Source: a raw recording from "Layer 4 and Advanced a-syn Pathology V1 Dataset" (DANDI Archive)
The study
Alpha-synuclein preformed fibrils (PFFs), which seed Lewy-like aggregates, were injected into mouse primary visual cortex (V1). Neuronal calcium was imaged there in vivo, in layer 4 at 3-6 months after injection (Scnn1a-Cre:GCaMP8s mice) and at an advanced stage of pathology (Thy1-jRGECO1a mice).

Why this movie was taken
It is one of many recordings collected to follow V1 activity after injection. It is a spontaneous activity run from live Scnn1a-Cre:GCaMP8s mouse 1160 at 4 months; the file does not say whether this mouse got fibrils or was a control. Two-photon GCaMP8s, mainly in layer 4 excitatory neurons, brightens when they fire; it does not label aggregates. Left: fluorescence, fixed contrast. Right: same field, dF/F above each pixel's 30th percentile in this clip, black 0% to white +83%; fine speckle is noise, embossed edges are tissue motion, and dim pixels are damped. The clip covers 0 to 59.6 s in 150 frames, about 0.4 s apart, each averaging 4 raw frames (10 Hz), from raw frames 806-1405 of 3000. Frames were rigidly aligned (up to 3 px), downsized and smoothed; bleaching was not corrected. Brief events are blurred by averaging. Spatial scale and depth are not given; orientation may be rotated or mirrored.

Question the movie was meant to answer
What spontaneous calcium activity occurs in this V1 field, where and when, and is any of it shared between cells?

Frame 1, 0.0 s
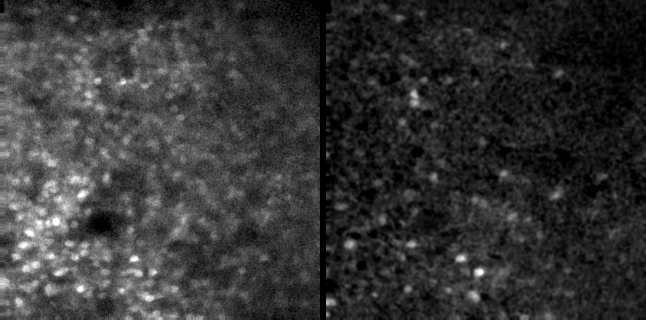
Layer 4 excitatory neurons of V1 are mostly quiet here, with a few cells carrying raised calcium. These neurons normally receive visual input from the thalamus, amplify it through connections with one another, and pass it mainly to layer 2/3. Without a stimulus they still fire, driven by ongoing thalamic and cortical input and by the animal's arousal. Spikes open voltage-gated calcium channels, and GCaMP8s brightens as it binds the calcium that enters. Alpha-synuclein is a presynaptic protein, so fibril-seeded aggregation could alter this activity, but this mouse's treatment is unknown and aggregates are not visible.

Somata with bright GCaMP8s crowd beside a dark, unlabelled gap, probably a blood vessel. Elsewhere cells are dimmer, perhaps from weaker expression or a different depth within the tilted cortex, so activity there is harder to detect. Resting brightness alone does not show firing. In dF/F, several compact, soma-sized spots stand out, strongest in a few cells along the border of the bright cluster, with a close pair well away from it and fainter cells in the dim region. Most labelled cells stay near baseline, so activity is sparse rather than a population-wide burst. One frame cannot show whether these cells rose together or are decaying from separate earlier events.

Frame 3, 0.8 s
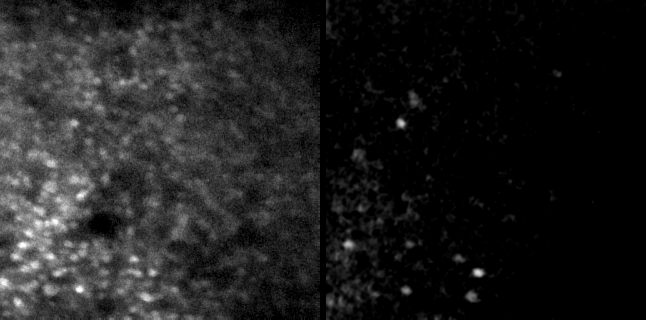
One layer 4 neuron has just fired while others are winding down, so these cells are not sharing a single event. Near the close pair noted earlier, a soma that was only partly raised at the start nearly doubles within 0.4 s and is still bright at 0.8 s, while the pair itself fades. That fast rise is what a burst of spikes would produce: calcium enters quickly, then is pumped out and unbinds from GCaMP8s.

Along the edge of the bright cluster, one soma dims steadily, while its stronger neighbour stays high throughout, probably because it keeps firing or began from a larger burst. This partly answers the question left open at the start: the active cells are at different phases, even when close together.

The diffuse signal also drops across the field, most completely in the dim region. Shared neuropil activity may be subsiding, but a slight focus shift or a change in light level would look the same.

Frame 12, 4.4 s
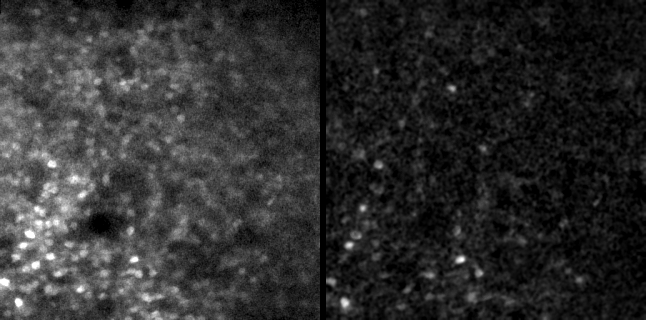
Layer 4 firing passes from cell to cell, with one clear moment of local sharing in the bright cluster. The neuron that fired by 0.8 s falls to about half by 2.0 s but stays raised for two seconds more, too long for one short burst, so it probably kept spiking at a lower rate. The strong soma at the edge of the cluster dims gradually, perhaps because declining spiking keeps resupplying calcium, while a faint neighbour brightens from about 3.2 s and overtakes it by 3.6 s.

At 2.0 s, at least six somata in and below the cluster rise within one 0.4 s step, while the diffuse signal is low. One of the strongest fades by 3.6 s, but at least four stay raised or climb further until about 3.6-4.4 s. Shared input or recurrent excitation could start them together, with unequal firing afterwards; the tissue also shifts at 2.0 s, so a focus change may exaggerate the step. Other cells start later, including one far from the cluster by 3.2 s. By 4.4 s a new ring-shaped signal fits calcium-loaded cytoplasm around a nucleus that excludes GCaMP8s.

The diffuse signal returns across the field by 4.0-4.4 s, leaving shared neuropil activity, focus and light level all possible causes.

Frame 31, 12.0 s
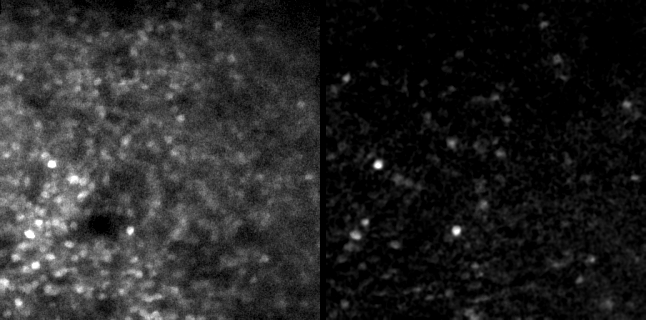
Activity moves to a different set of layer 4 neurons. The somata that led at 4.4 s, below the dark gap and in the bright cluster, lose about half their signal by 6.4-6.8 s, as calcium clears after firing slows. Two others take over. The soma at the cluster's upper edge dips near 6.4 s, is partly raised from 7.2 s, then surges at 9.6-10.0 s. The one beside the gap, low at 8.0 s, surges at 9.2-10.0 s. Both are still very bright at 12.0 s. Since GCaMP8s normally decays within about a second after a brief burst, they are probably still firing repeatedly. Their main rises come within less than a second of each other, and another cluster soma and a distant one join by 10.0-10.8 s, so a shared drive is possible; the head start of the upper-edge cell argues against a single trigger.

Several cells in the dim region are raised together at 8.0 s, but at least two had begun by 6.8 s, so this is loose overlap. Another there peaks around 9.6 s and fades by 10.8 s. The diffuse signal falls again by 12.0 s while both strong cells stay bright, so their rise is not simply a field-wide brightening.

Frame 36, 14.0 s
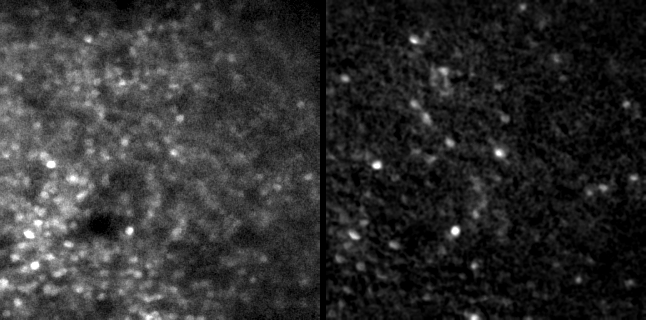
A loose group of layer 4 neurons joins in, the clearest hint of shared activity so far. Two cells between the bright cluster and the dim region brighten gradually; one fades slightly by 14.0 s while its neighbour reaches its highest level. At 13.6 s, a close pair farther from the gap rises together, along with a faint soma beyond them and a pair deep in the dim region. The faint soma is bright by 14.0 s. Slight tissue motion at 14.0 s distorts some shapes, but several rises were already visible before it, so motion alone does not explain them. Common thalamic or cortical input, or recurrent excitation, could recruit these cells within about 0.4 s, though one overlap could be chance.

The two strong somata stay bright throughout, supporting continued firing, so the newcomers add to their activity rather than replace it. The diffuse signal jumps and falls between 12.0 and 12.8 s without matching somatic changes, making focus or light level more likely than neuropil for that flicker.

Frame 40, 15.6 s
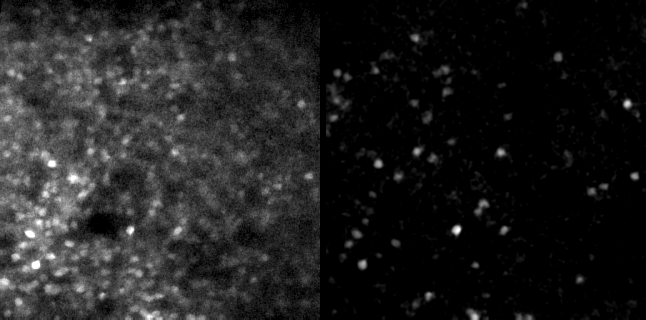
Layer 4 firing now turns over cell by cell while the number of active neurons stays high, so the loose group seen at 14.0 s looks like part of a longer, staggered period of raised activity. The soma beside the gap stays bright, but the one at the cluster's upper edge weakens from 14.8 s, so these two long-active cells are separating. The strongest newcomer stays high through 14.4 s, then fades slowly, while its neighbour nearly returns to baseline.

Others start at different times: a cell across from the gap by 14.4 s, one nearer the cluster that peaks around 15.2 s, and one deep in the dim region that jumps at 15.2 s. A different cell brightens only briefly at 14.4 s, as a short burst would. Several neighbours far from the gap appear together at 14.8 s, perhaps through shared input, though slight focus movement could contribute. Many somata remain raised when the diffuse signal drops at 15.6 s, so their activity is not merely field-wide brightening.

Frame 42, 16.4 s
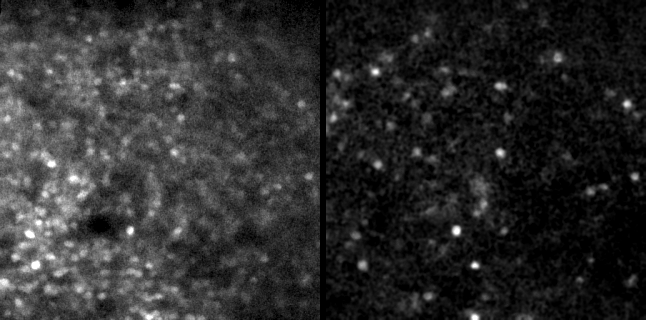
Layer 4 firing keeps changing hands, with three neurons stepping up while several others quieten. A soma far from the gap climbs steadily from a faint start at 15.6 s, as it would if spikes were adding calcium faster than it clears. Two more, one close to the persistently bright soma beside the gap and one well away from it, rise mainly between 16.0 and 16.4 s. Shared input could recruit this separated pair, but a single coincidence may be chance.

A cell across from the gap and several in and around the bright cluster fade, consistent with reduced firing. The soma beside the gap stays high, so it is probably still spiking.

A broad, curved patch also brightens near the gap. It is larger and softer than a soma, so it could be active neuropil, but a focus shift beside the vessel is at least as likely because the diffuse signal rises field-wide too. The fading somata run against that rise, so it does not explain the turnover.

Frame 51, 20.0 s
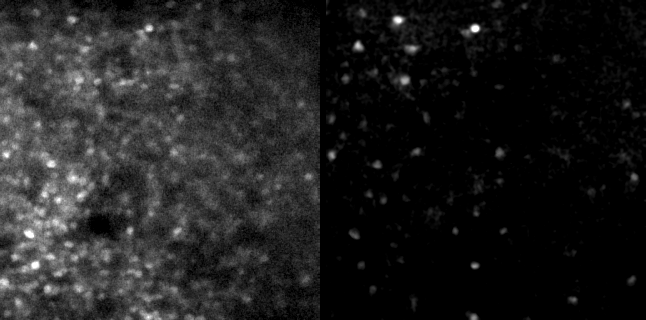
Layer 4 activity changes hands within about a second: many neurons active until then wind down together, while a distant group far across the field from the gap starts up. The soma beside the gap, high since about 9.2 s, weakens from 17.6 s and falls sharply at 18.8 s. From 18.8 to 20.0 s the strong newcomer between the cluster and the dim region, four dim-region somata and others also drop. More cells lose signal near 19.2 s than independent timing would produce, so a shared drive has probably fallen. In the bright cluster another cell rises at 17.6 s, peaks at 18.4 s and is gone by 19.2 s.

In the distant group, one soma brightens from 17.6 s and fades as its immediate neighbour jumps at 19.2 s. At least three others start at 18.8-19.2 s, and another surges at 20.0 s. Shared input or recurrent excitation could recruit this group almost at once. Tissue motion at 18.8 s blurs the onsets, but the inactive cells look the same before and after and the strongest newcomers stay bright as the diffuse signal falls at 20.0 s, so they are probably firing.

The curved patch outlasts the dimming at 16.8-17.6 s, and a soma at its end brightens at 18.4 s. This makes local activity more plausible, though a local focus shift remains possible.

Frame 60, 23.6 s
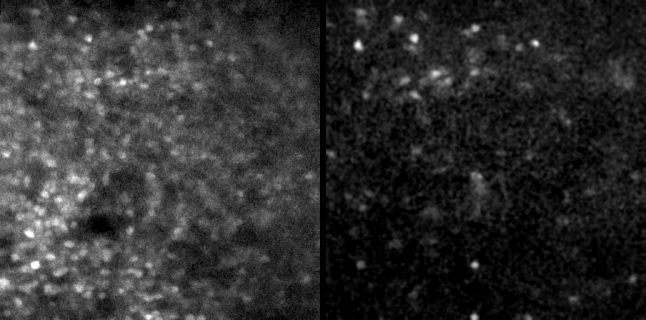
Layer 4 firing stays concentrated in the distant group but passes to new members, while somata elsewhere mostly quieten. Its two strongest cells at 20.0 s dim gradually, as calcium clears after firing slows, while a third stays bright. Between these cells and the gap, adjacent somata emerge by 21.2-21.6 s, strengthen by 22.4 s and remain raised, with another nearby cell joining by 22.4 s. Another soma in the group jumps by 23.2 s, and one farther toward the dim region by 23.6 s. Close spacing and staggered starts suggest recurrent excitation or a shared regional drive rather than one synchronous trigger.

The diffuse signal climbs from 21.6 s, mostly outside the bright cluster. Active neuropil could explain it, but tissue displacement with a slight focus change is also plausible. The patch beside the gap was already raised at 20.8 s, when the diffuse signal was low, and persists; local neuropil activity is therefore a stronger possibility, though vessel or focus movement is not excluded.

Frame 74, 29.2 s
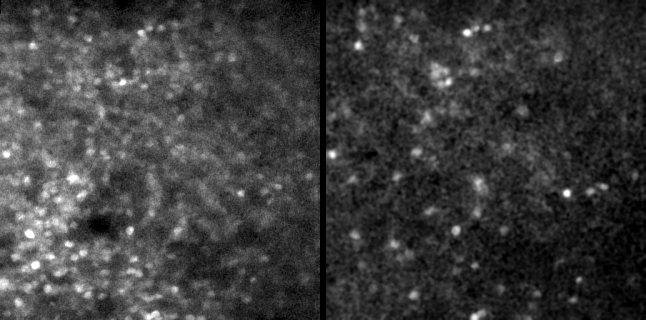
Layer 4 firing persists in the distant group but again spreads beyond it, reaching a new trio in the dim region by 29.2 s. Within a row of three adjacent somata in the distant group, the strongest signal passes along one way between 25.6 and 27.2 s, then switches to the cell at the opposite end by 28.0 s. A nearby knot of cells is raised at 25.6 s, dims, then brightens again by 27.6 s, while a neighbour peaks at 26.4-27.2 s and fades. Repeated, alternating bursts fit recurrent excitation or a fluctuating regional drive.

In the dim-region trio, one cell was faintly raised from 27.2 s; the strongest appears only after 28.8 s, so shared input is possible but their starts are not all simultaneous. The soma beside the gap, the one long active earlier, also resumes from about 28.4 s. Tissue motion then distorts some shapes, and the diffuse signal rises at 29.2 s, so that late field-wide increase may be partly focus or light level.

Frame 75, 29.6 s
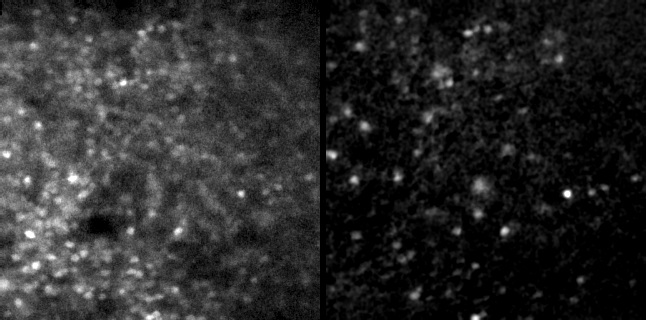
Layer 4 neurons near the bright cluster start firing while the distant group subsides, so activity shifts again rather than spreading everywhere. A soma beyond the cluster's edge, near baseline at 29.2 s, is clearly raised at 29.6 s with a fainter neighbour, and two at the cluster's upper border strengthen. On the other side of the gap, another soma jumps from faint to bright. These rises within one 0.4 s step could reflect shared input, but one coincidence is weak evidence.

The soma beside the gap already dims, so its renewed activity looks like a shorter burst than its earlier sustained firing. In the dim-region trio, the strongest cell stays high as its two neighbours fade, so they no longer follow each other.

The diffuse signal drops across the whole field, supporting focus or light level as part of the 29.2 s rise, although subsiding neuropil may contribute. Somata that brighten against this drop are probably firing. The patch beside the gap persists.

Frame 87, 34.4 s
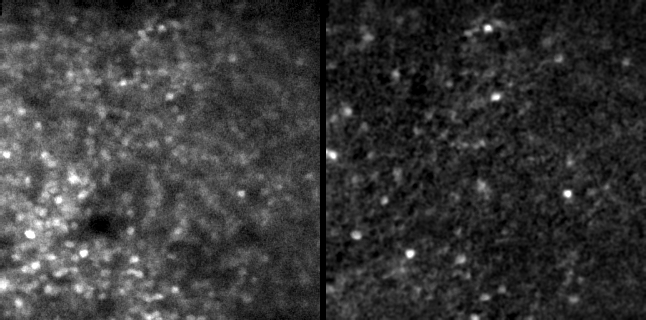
Layer 4 firing moves deeper into the bright cluster, where cells start one after another rather than in a shared burst. A soma bordering the gap is faint at 30.4 s, clear by 30.8-31.2 s, strongest near 32.8 s and still high at 34.4 s, which suggests repeated spiking. A close neighbour brightens with it at 31.2 s but soon fades, so any common input drove them for different durations. Two more cluster cells strengthen by 32.8-33.6 s, while the pair at the upper border winds down.

The soma across the gap that jumped at 29.6 s fades gradually, to about half by 30.8 s and near its starting level by 32.0 s, slower than a single brief burst, so its firing probably tapered off. Far away, the distant group quietens, but one cell on its gap-facing side starts by 31.2 s and one in its row of three jumps by 33.6 s; both are strong at 34.4 s. The strongest cell of the dim-region trio outlasts them all, dipping near 32.8 s and recovering.

The diffuse signal rises by 33.6-34.4 s without matching these onsets. The patch beside the gap weakens by 32.8 s and returns as that signal rises, so focus remains a real alternative to neuropil.

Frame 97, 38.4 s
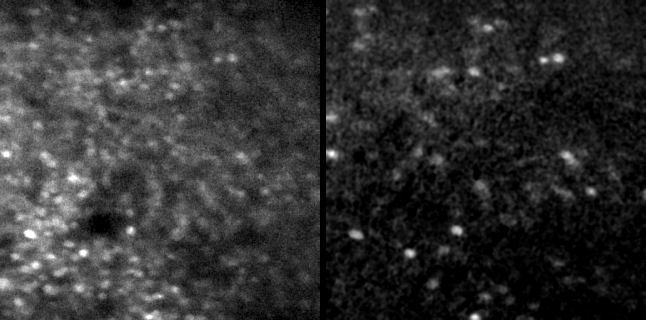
Layer 4 firing returns to the distant group and its surroundings, with an adjacent pair giving the clearest local overlap. Both somata of this pair, near the dim region, rise at 36.0-36.4 s; one peaks near 36.8-37.6 s and then weakens, while the other stays up. Shared input or direct coupling could explain the joint start, with unequal spiking afterward.

Of the two distant cells that led at 34.4 s, one declines slowly and is still raised at 38.4 s, while the other halves by 35.6 s, rebounds at 36.0 s and then fades, so it probably fired a second burst. Others farther along brighten by 36.4-37.2 s. The strongest dim-region cell finally winds down, while a neighbour, faint at 35.6 s, becomes clear from 36.0 s and stays raised. Beside the gap, a soma strengthens between 36.4 and 36.8 s and stays high, so it probably keeps firing. The cluster soma bordering the gap remains bright through 38.0 s, then weakens.

By 38.4 s the diffuse signal has risen around the distant group but fallen near the gap, and somata look smeared. Tissue motion or focus tilt is therefore likely, making the elongated signal newly seen in the dim region uncertain.

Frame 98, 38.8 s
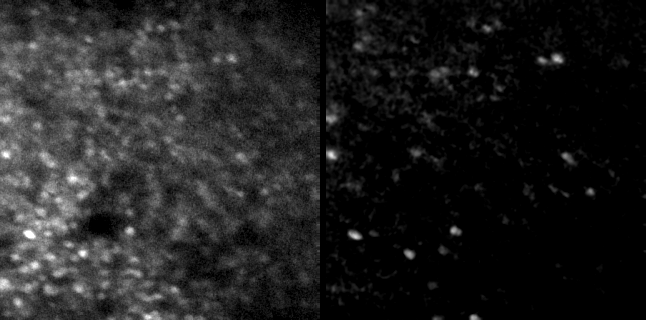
Layer 4 keeps the same active neurons over this 0.4 s, with no convincing new onset. The diffuse signal collapses across nearly the whole field, but the most strongly raised somata stay bright: the adjacent pair, the cells beside the gap and in the bright cluster, and one in the dim region. Their calcium signals therefore stand apart from the background. They may still be spiking, although one step is too short to separate continued firing from slow clearance of an earlier load. Within the pair, the weaker cell dims a little more than its partner, continuing their unequal decline.

So fast and widespread a drop, with slight tissue displacement, fits a change in focus or light level better than neuropil falling quiet, though neuropil may contribute. Several faint somata and the soft patch beside the gap nearly vanish with it, so their earlier rise is weak evidence of firing. The elongated dim-region signal breaks into thin fragments, making motion its likelier source.

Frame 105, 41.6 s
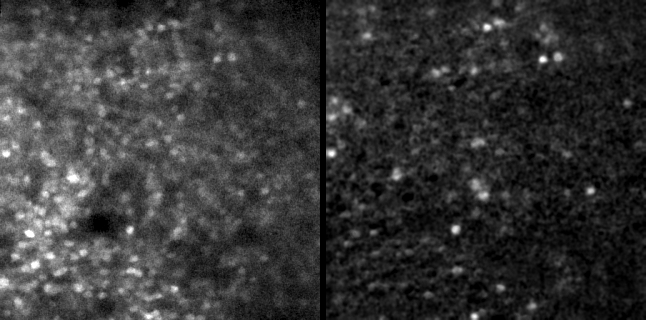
Layer 4 neurons take turns again, and the adjacent pair now swaps roles. The member that was weaker at 38.8 s dips at 39.2 s, draws level by 40.0 s and climbs strongly by 41.2 s, while its partner keeps falling to a low at 40.4 s before recovering part of the way. A shared input may have started them together, but this opposite course shows that each cell also fires on its own schedule.

The soma beside the gap also dips, then recovers by 40.4-40.8 s, as renewed spiking would produce, while the two strong bright-cluster cells fade. Far from the gap, one soma is only briefly clear around 39.6-40.0 s, whereas another jumps by 40.0 s and stays high. A small group at the field's edge is raised by 40.8 s, and a cell at the cluster's upper edge by 41.2-41.6 s.

Near the gap, a soft signal sharpens into two soma-sized spots by 41.6 s, so some of the earlier patch there may have been cell bodies rather than neuropil. The diffuse signal climbs again from 40.0 s, and tissue displacement in the cluster by 41.6 s makes the faintest rises uncertain.

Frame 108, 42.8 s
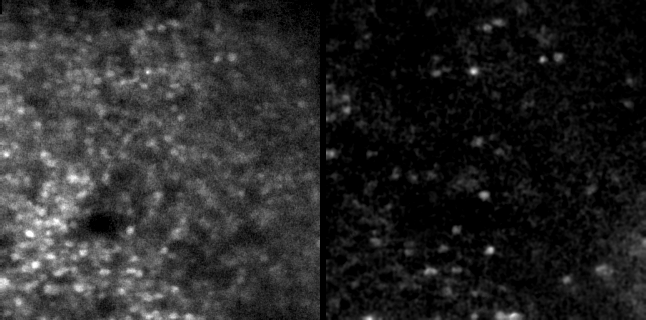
Layer 4 begins a switch-over: neurons that have been active for seconds fall together as a few others start. By 42.4 s a soma in the distant group brightens, as do one between the gap and the dim region and a small group at the field's edge below the cluster. All stay raised at 42.8 s as the diffuse signal collapses, so they have probably fired.

At 42.8 s at least seven long-active somata lose roughly half their signal or more in one 0.4 s step. They include both members of the adjacent pair, one of the distant row of three, and cells in the cluster and the dim region. Each loses about three times as much as the surrounding diffuse signal, so focus or light level alone is unlikely. Firing that stops at many sites together, followed by calcium clearance, fits better and would need a shared drive to fall away. The soma beside the gap had already been fading from 42.0 s.

Two dim-region somata also emerge by 42.4 s, but a broad haze brightens beside them and persists. Regional neuropil activity could explain it, though a local focus tilt would raise both. Of the two spots resolved near the gap, only one clearly survives the drop, strengthening the case that it is an active cell body.

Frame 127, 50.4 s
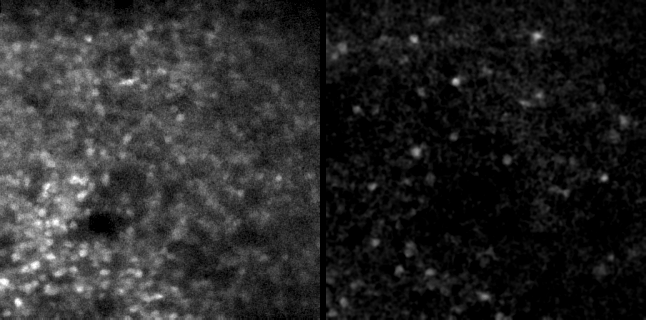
Layer 4 completes an abrupt change of active neurons, the strongest shared event of the recording so far. By 44.0 s, 18 of 20 cells raised at 42.4 s have lost more than half their signal, across the whole field. Their brightness against their surroundings returns to its earlier quiet level, and most inactive cells still look the same, so they have probably stopped firing rather than left focus, although a small focus shift may add to the 20-25% diffuse drop. The tissue is unusually still from about 43.6 to 47.6 s, so a change in arousal or movement could remove a common drive, but behaviour is not recorded here.

A nearly new set then starts, mainly in the bright cluster. A soma below the gap, faint at 44.0 s, is very bright by 44.4 s. Its neighbour, faint earlier, strengthens by 45.6 s, along with several other cluster cells, while a soma at the gap-facing border peaks at 47.2-48.0 s. Dim-region somata join from 43.2 s and by 45.6 s. This order over seconds fits recurrent excitation or a shared slow drive better than one synchronous burst.

By 50.4 s the cluster is largely quiet even though the diffuse signal has partly returned, so its firing has probably slowed. Scattered cells toward and within the distant group are now active, including a new one between it and the cluster and one in the distant group raised since 47.2-48.0 s, whose stretched shape may be motion.

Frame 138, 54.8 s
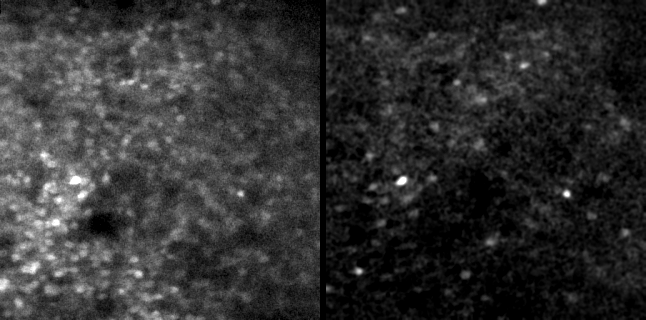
Layer 4 activity stays sparse, but two well-separated bright-cluster neurons now follow the same course. The soma at the cluster's upper border and one deep in the cluster are both faintly raised at 52.4-52.8 s, dip at 53.2 s and surge together at 53.6 s. Both start against a very dark background, so calcium entry during spiking explains them better than focus or light level. The matching lead-up and onset favour a shared input, although a single pair leaves chance open. By 54.8 s the deeper cell has begun to weaken while the border cell stays high, probably from a longer burst.

A dim-region soma rises from 50.8 s, is bright by 51.2 s and remains raised, so it probably keeps firing. In the distant group, the stretched soma stays bright through the 52.0 s background drop, supporting real activity; it fades as a neighbour emerges, and another starts by 54.0-54.4 s. The late diffuse rise there resembles earlier flicker, so neuropil remains uncertain.

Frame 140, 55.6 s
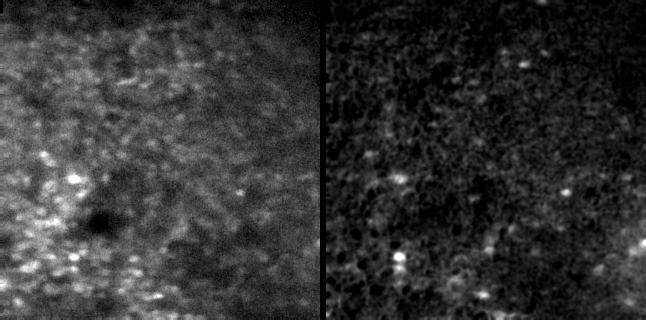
Tissue movement now obscures layer 4 firing, so apparent new activity needs caution. The upper-border soma of the bright cluster stays strong through 55.2 s, then looks weaker and smeared at 55.6 s, which could be calcium clearing, displacement or both. The deep-cluster soma that fired with it has been sinking since 54.0 s and is well below half of its peak by 55.6 s, a decline that began before the worst distortion and so supports a shorter burst there. The long-active dim-region soma holds through 55.2 s and slips only slightly at 55.6 s, so it is probably still firing.

Deeper in the cluster, one soma becomes very bright at 55.6 s with another signal just below it. The lower one was faintly present at 55.2 s. A burst is plausible, but soma-sized dark spots nearby suggest that bright cells have moved out of their usual positions, so displacement could create part of this rise. At the far edge of the dim region, a haze begins by 55.2 s and strengthens around a bright spot; local neuropil and somatic activity could contribute, but focus tilt is equally plausible.

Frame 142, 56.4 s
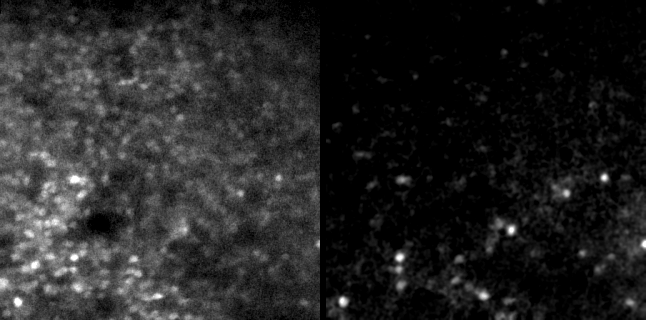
Layer 4 neurons start firing at several separated sites as the tissue settles. The bright-cluster soma that was in doubt at 55.6 s stays compact and bright through 56.4 s, along with the cell below it and a third that is clear by 56.0 s. Displacement alone is now a less likely cause, and these neighbours may share local input or recurrent excitation.

Between the gap and the dim region, one soma jumps by 56.0 s. Another at the cluster's outer edge appears then and strengthens by 56.4 s, while a dim-region soma is faint at 56.0 s and bright 0.4 s later. These near-coincident starts could reflect common input, but their differing rises do not show a single trigger. All three brighten or hold as the diffuse signal collapses, so calcium entry explains them better than focus or light level.

The upper-border soma fades as its burst clears. At the far edge of the dim region, the haze shrinks but its bright spot persists, favouring an active cell there.

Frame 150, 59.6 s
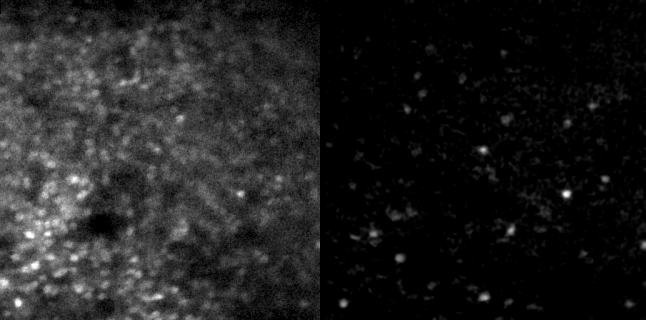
Layer 4 neurons mostly wind down together from the recent overlap, while one in the dim region fires again. The bright-cluster somata, the one between the gap and the dim region and a dim-region neighbour stay bright to about 58.0 s, then weaken by 58.4 s. Calcium clearance explains the lasting decline, though tissue motion and a field-wide drop exaggerate that step and some partly recover at 58.8 s. The re-firing cell fades to its lowest at 58.4 s, then surges to become the brightest by 58.8 s. It stays so at 59.2 s against a dark background while its neighbour keeps fading. Renewed spiking is therefore likelier than focus or light level.

At 59.6 s, one soma far from the cluster brightens again after a weaker rise at 57.6 s, and a bright-cluster soma strengthens. Shared input is possible, but the background also rises slightly.

Across this minute, activity is sparse and turns over between cells, with local overlaps lasting seconds and no convincing population-wide burst. The clearest shared event is a loss rather than a gain: most active cells fell silent together at 42.4-44.0 s and a nearly new set followed. Alternating neighbours suggest partly shared drive with individual firing, but mouse treatment is unknown, so nothing here can be attributed to fibrils.

